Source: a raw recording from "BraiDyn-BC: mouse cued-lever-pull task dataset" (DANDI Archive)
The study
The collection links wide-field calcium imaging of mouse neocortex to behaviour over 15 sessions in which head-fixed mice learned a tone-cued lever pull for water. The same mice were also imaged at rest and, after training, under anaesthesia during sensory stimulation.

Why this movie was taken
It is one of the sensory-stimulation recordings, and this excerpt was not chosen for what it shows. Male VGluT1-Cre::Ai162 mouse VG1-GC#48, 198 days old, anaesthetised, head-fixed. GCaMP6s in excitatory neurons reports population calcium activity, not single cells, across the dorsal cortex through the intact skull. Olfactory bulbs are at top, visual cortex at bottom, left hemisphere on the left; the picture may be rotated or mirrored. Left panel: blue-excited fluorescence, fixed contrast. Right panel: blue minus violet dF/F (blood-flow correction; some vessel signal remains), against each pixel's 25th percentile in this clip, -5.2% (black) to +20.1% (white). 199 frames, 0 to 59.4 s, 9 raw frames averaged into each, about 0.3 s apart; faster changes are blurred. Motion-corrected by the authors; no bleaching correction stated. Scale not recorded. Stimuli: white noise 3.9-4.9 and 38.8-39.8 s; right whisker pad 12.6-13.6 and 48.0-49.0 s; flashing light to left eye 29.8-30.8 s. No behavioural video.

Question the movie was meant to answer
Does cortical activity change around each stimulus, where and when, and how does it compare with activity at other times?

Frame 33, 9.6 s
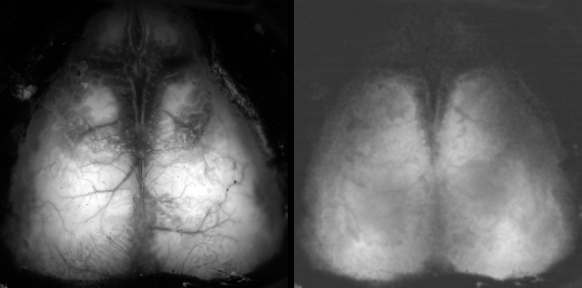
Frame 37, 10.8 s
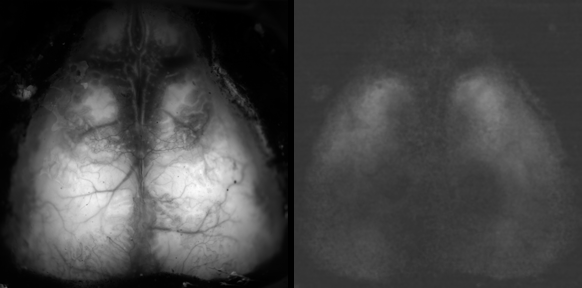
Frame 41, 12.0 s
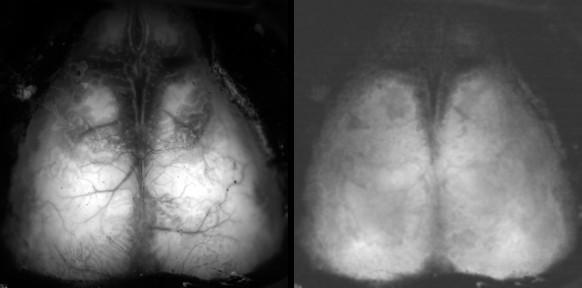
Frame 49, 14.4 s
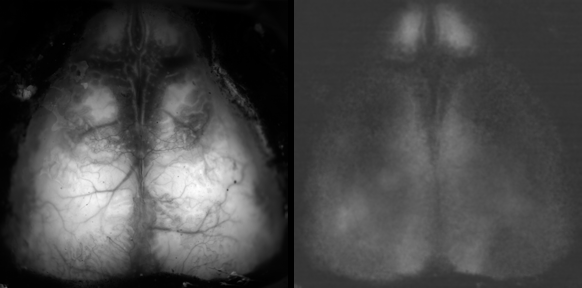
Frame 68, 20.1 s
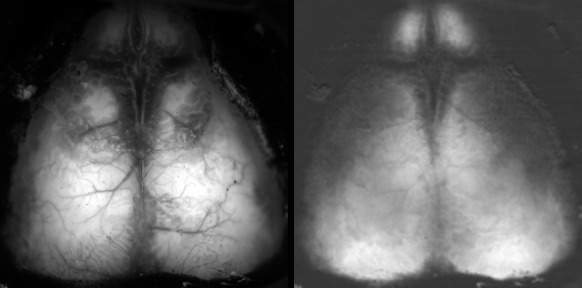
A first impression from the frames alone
Visual cortex is selectively weak, then below its surroundings, after both whisker stimuli. Seen: in many events visual cortex is among the strongest regions and the last to fade. After both whisker stimuli this reverses. Right visual cortex is dim at 13.5 s and is a dark patch at 14.4-15.0 s. At 49.2 s visual cortex on both sides is dim behind a fairly sharp boundary while parietal and left lateral cortex are bright, and right visual cortex is dark at 49.8-50.7 s. Known: activating one sensory cortex can inhibit another through corticocortical recruitment of inhibitory cells. Inference: whisker input may suppress visual populations across modalities. The rival reading is refractoriness, because visual cortex had just peaked at 12.0 and 47.7 s, about 1 s before each rebound.

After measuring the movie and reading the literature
Visual cortex dim after whisker stimulation, suppression unproven
After both whisker stimulations in this recording of one anaesthetised mouse, visual cortex was dimmer than the rest of the cortical surface, but this was absent in all three whisker trials recorded from the same mouse two days later, and the data cannot say whether visual cortex was inhibited or simply not re-excited.

Under this anaesthesia the cortex produces large spontaneous waves every one to four seconds, and visual cortex is often their brightest part. After both whisker stimulations in this clip (2 of 2) that order reversed. This is visible and measurable: at 13.5 s left barrel cortex stood at 15.3% and right and left visual cortex at 9.1 and 10.9%; at 48.9 s at 14.8, 8.4 and 7.8%. Raw fluorescence agrees, without saturation or repeated frames. A time-shift test is borderline, p about 0.05.

It is not general. In the same mouse two days later visual cortex joined the whisker wave in 3 of 3 trials. In two other mice it was low in 3 of 3, but in two of those it was low before the stimulus. So a deficit beginning after the stimulus appears in 3 of 8 trials, in two of three mice.

Suppression is not shown. Both stimuli here followed a large visual peak by 0.3-0.6 s. Up to 1.5 s after that peak, visual cortex kept more activity than nearly all spontaneous peaks (at least 10 of 12 on the right); by 2.1 s more than only 4. During stimulus 1 it rose again. This control is lenient, since most spontaneous peaks are not followed so soon by fresh input. Sharp dark visual patches also occur without whisker input.

Nor is suppression excluded, and two simpler accounts did poorly. Refractoriness alone: two of two matched spontaneous rebounds in this movie recruited visual cortex fully. Origin in barrel cortex: spontaneous waves strong in barrel cortex were strong, not weak, in visual cortex, and 0 of 11 showed a deficit in both hemispheres. Pooled matched rebounds are lower after whisker input (4 against 17, p=0.03), but two of the four are the events that prompted the test, one of the others began before its stimulus, and the last shows no deficit.

I therefore keep only the description: in these two trials visual cortex was partly re-recruited while barrel cortex responded. The cause is untested. Baseline choice, reference regression, 0.3 s averaging and a clip with two whisker trials affect the size and could hide brief inhibition; chance phase of the slow wave could produce the pattern.

The source passages read do not discuss it. The nearest opened papers report that evoked slow waves depend on time since the last wave (PMC9722264) and that whisker input suppresses visual responses, contralaterally only (PMC11003985); event 1 here is stronger ipsilaterally. All whisker trials of the full sessions, sorted by visual activity at onset, would decide whether anything remains.

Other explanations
1. True whisker-to-visual suppression of ongoing activity, about 0.2.
FOR: known circuit for visually driven activity (PMC11003985). Matched rebounds: 4 whisker rebounds against 17 spontaneous ones pooled over movies, lower in whisker, one-sided p=0.03 for each side; right V1 at or below -4.4 in 3 of 4 whisker and 1 of 17 spontaneous (threshold chosen after seeing the data). The pattern barrel up with V1 down is not reproduced by spontaneous barrel-strong waves (0 of 11).
AGAINST: 2 of the 4 whisker rebounds are the ones that prompted the test; without them the residuals are +1.7 and -6.7, and the -6.7 began before its stimulus. The share below zero does not differ (3 of 4 against 10 of 17, Fisher p=1.0). 0 of 3 in the same mouse's other session. Event 1 is stronger on the right, ipsilateral to the stimulated pad, where the published effect is absent. V1 rises during stimulus 1.

2. Local refractoriness alone, about 0.1.
FOR: one spontaneous case (rec_16130893, 52.8 s, -6.0). AGAINST: 16 of 17 matched spontaneous rebounds lack a deficit this deep in right V1.

3. Chance phase of the slow wave or processing, about 0.1. The percentile baseline, regression reference, haemodynamic subtraction and 0.3 s averaging can change the size. Front-to-back waves give deep negative V1 residuals without whiskers (-6.9 before the flash; -7.4 after the second noise). The clip holds only two whisker trials, so chance phase is possible (p about 0.05).

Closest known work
PMC9722264 (opened, passages), nearest for the state: mice, wide-field calcium, slow-wave anaesthesia (isoflurane). Same: sensory responses vary with time since the last spontaneous wave (about 2 s refractory period) and spread as waves. Differs: the passages read do not describe V1 staying dim while a tactile wave is present.

PMC11003985 (opened, passages), nearest for the mechanism: contralateral whisker stimulation suppresses visually driven VISp responses through barrel-cortex input onto fast-spiking cells; no ipsilateral effect. Differs: here there is no visual stimulus at the time, and the dimness is ipsilateral or bilateral.

Not opened, abstracts only: PMC8285666 (whisker cue lowers orofacial sensorimotor cortex, awake task), PMC3733618 (state-dependent waves in rat visual cortex).

Left as new: at most, two trials in one session in which ongoing V1 activity is relatively weak during a whisker response.

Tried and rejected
- Residual on the cortical mean: inflated by the barrel response, so repeated with anterior cortex as reference.
- Refractoriness as sole cause: not supported.
- 'Barrel-centred waves recruit V1 poorly', my own earlier inference: tested on spontaneous waves and came out against. Dropped.
- Absolute fall below ordinary decay: not found up to 1.5 s; at 2.1 s V1 is below most spontaneous traces.
- White noise as control: no pooled V1 deficit at 0.6-1.5 s (p=0.51, 0.70), but the second noise in this movie is followed by a -7.4 dip at about 2 s.
- Not run: full sessions, 30 Hz data, electrodes, silencing. Awake movies not opened (no whisker stimulus).

